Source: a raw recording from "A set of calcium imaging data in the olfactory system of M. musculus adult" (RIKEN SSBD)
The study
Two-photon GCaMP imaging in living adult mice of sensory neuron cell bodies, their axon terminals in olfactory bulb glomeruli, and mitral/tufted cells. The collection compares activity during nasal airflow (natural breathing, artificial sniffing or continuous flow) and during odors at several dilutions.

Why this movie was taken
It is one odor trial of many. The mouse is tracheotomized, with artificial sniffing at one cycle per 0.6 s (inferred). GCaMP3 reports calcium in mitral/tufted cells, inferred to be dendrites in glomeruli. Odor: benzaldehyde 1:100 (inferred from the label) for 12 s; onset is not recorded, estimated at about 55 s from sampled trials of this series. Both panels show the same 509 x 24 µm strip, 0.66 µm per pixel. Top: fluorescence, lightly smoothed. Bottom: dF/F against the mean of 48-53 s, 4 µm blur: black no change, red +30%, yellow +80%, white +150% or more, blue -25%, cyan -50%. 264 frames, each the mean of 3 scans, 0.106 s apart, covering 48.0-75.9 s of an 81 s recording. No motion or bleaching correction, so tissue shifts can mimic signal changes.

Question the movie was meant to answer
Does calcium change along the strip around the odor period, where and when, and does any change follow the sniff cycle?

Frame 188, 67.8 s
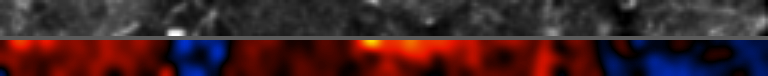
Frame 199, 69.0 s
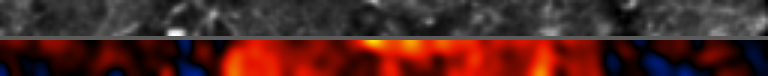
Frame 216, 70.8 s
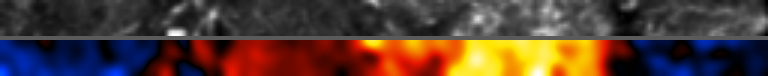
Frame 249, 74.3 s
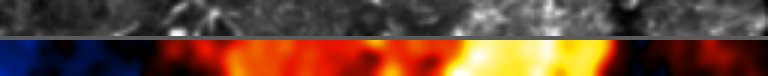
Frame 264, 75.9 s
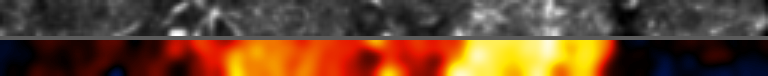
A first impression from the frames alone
A strongly driven glomerular territory falls almost to baseline after odor, then re-excites for over 7 s. Seen: GCaMP3 drops to about 6% by 68.7 s, steps up at intervals of about 0.6 s from 69.6 s, and holds at about 90-119% to the end. The plateau has the same sharp borders and bright processes as the odor response. Tissue position has nearly returned to its baseline by 74 s, yet the signal stays high, so drift explains it poorly. Established: GCaMP3 clears in a fraction of a second, so slow indicator decay cannot produce a fall and a second rise. Inference: candidates are an off-response, a self-sustaining glomerular state after post-odor inhibition lifts, or odor re-released from the tubing or mucosa. Lingering odor alone does not easily explain a silent gap of about 1.7 s.

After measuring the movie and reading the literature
Smell unit re-lights, half a sniff late
In 4 of 4 trials from one field in one mouse, after a 12-second strong smell ends, the most strongly driven unit of the olfactory bulb falls nearly to rest for about two seconds, then lights up again until the recording excerpt ends, now pulsing about a third of a second (roughly half a sniff) later than it did during the smell, for reasons not yet tested.

Not testable here: odor at the nose, blank trials, axon input, other odors or mice. The cause is therefore open, and all counts concern one field in one mouse.

A glomerulus that responds to odor is expected to fade when the odor stops. Here the most strongly driven territory, C, does something else in 4 of 4 trials. In the main trial it falls from 73% to 5%, spends about 2 s below 30%, then climbs to 104% and stays at 90-119% to the end of the excerpt. The first reader's numbers are right. Half-rise falls between 70.07 and 70.49 s in the four trials. Territories A and D stay at baseline. Drift or slow indicator cannot give a fall and then a confined rise. C is not alone: B and the zone between them also re-rise.

The sniff rhythm gives the most telling detail. My first test of it was partly circular, so I compared C with A in the same time windows. During odor C leads A by 0.07-0.12 s; on the plateau it lags by 0.24-0.28 s. The two are more than 0.15 s apart in 44 of 44 plateau cycles and 3 of 72 odor cycles. C's centre shows it as well as its border. Averaging three scans blurs each pulse but treats all territories alike.

What is untested is why. Residual odor acting on recovering sensory neurons (about 42%) explains why the units with the largest responses return. But A fades as much as or more than B and does not rebound, while B does, so fading alone does not predict the rebound. The plateau is flat, not a washout. A circuit off-response (about 42%) explains the flat level and B's nearly unpulsed rise. D pulses late in clean air even before odor, so late timing need not come from odor; it also means that the late phase itself is not special to the rebound. A strip without rebound pulses as strongly as C, though in phase with A, so motion in depth is not fully excluded for the pulse.

The nearest paper I opened, PMC13066794, reports seconds-long OFF activity in mouse M/T glomeruli, anticorrelated with ON. What may be new is the return of an ON-driven territory after a gap, with its sniff pulse moved half a cycle. The source paper and Patterson 2013 could not be read, and either may contain it. Decisive tests: a photoionization record at the nose, blank-valve trials, axon imaging of C, and stopping airflow during the plateau.

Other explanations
1. Circuit off-response (about 42%): M/T dendrites released from inhibition or tonically excited, with each clean sniff bringing inhibition. For: phase change from the first rebound cycles, flat plateau, B's nearly unpulsed rise, and D's late phase in clean air, which shows that late timing need not come from odor. Against: confined to the units most excited by the same odor, whereas published bulb OFF patterns are anticorrelated with ON. Not distinguishable from the peripheral account here.

2. Purely self-sustaining state with no sensory influence (about 4%). Against: sniff-rate pulse of 7% of current fluorescence in C.

3. A second, weak odor delivery from the valve (about 9%). For: reproducible timing. Against: A and D do not respond and timing differs from odor; a weak pulse reaching only sensitive units remains possible. Needs a nose odor record.

4. Drift, focus change, bleaching, display or slow GCaMP3 (about 3%). Against for the rebound: silent neighbors, 4 of 4 repeats, fall before rise. For the pulse: residual motion in depth is not excluded, since a non-rebounding strip pulses equally strongly, but it does so in phase with A, and C's centre pulses late.

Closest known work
PMC13066794 (opened): the nearest. Mouse M/T dendrite glomerular imaging; odor OFF responses persist for seconds. Same: long post-odor activity in M/T glomeruli. Different: ON and OFF ensembles are nearly mutually exclusive and anticorrelated, with suppression of ON responders, whereas here the most ON-driven territory comes back. Left as possibly new: ON-gap-ON in one territory, with the sniff pulse moved half a cycle; the passages I read do not report this.

PMC3578271 (opened): 2% of responding glomerular regions and 3% of juxtaglomerular cells show OFF responses, transient in its example; no ON-gap-ON in the passages read.

PMC4219419 (opened): no 'off' responses in almost 1000 external tufted cell-odor pairs; mitral cells occasionally show them.

PMC8059884 (opened): glutamate onto M/T dendrites can outlast odor and return slowly; no gap followed by a rise in the passages read.

PMC5951802 (opened): glomerular responses decline until odor offset, as C does.

PMC4585128 and PMC11908152: opened, no match to the searched offset words. The abstract of PMC4585128 supports reduced peripheral input in habituation.

PMC5719977 and PMC6597857: opened, no relevant passage found.

PMC5960692 (opened): fly; off and prolonged responses in sensory axons and projection neurons, so such dynamics can be peripheral.

PMC3761593 (not available): Patterson 2013, title cited in PMC5960692 as 'persist as an odor afterimage'; the key unread paper.

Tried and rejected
Drift: the shift is at most about 2 display pixels, and rebound and pulse stay with and without registration. Saturation: the colour panel clips in early odor, so gray was used for ratios. Circular clock: my first phase test fitted its frequency to A; replaced by concurrent C-A lag and per-cycle counts. Motion as the source of the late pulse: bright spot, dark gap, process strip and C's centre measured; none of the in-phase structures can give the late phase, but motion in depth is not measured. Fading during odor as predictor of rebound: came out against, A versus B. Sniff locking of B's rebound: 0.9-3.1% of fluorescence, no consistent lag. Leftover from an earlier trial: C's pre-odor slope -0.1 to 0.8%/s.

Processing: each frame averages 3 scans (0.106 s), leaving about 5.6 samples per sniff. This blurs the pulse shape and lowers its amplitude but affects all territories alike, so it cannot create a C-only half-cycle change. The excerpt ends at 75.9 s of 81 s, so the duration is a lower bound. A single thin strip, without depth, cannot exclude signal from out-of-focus tissue. The display's gamma and black level are inferred.

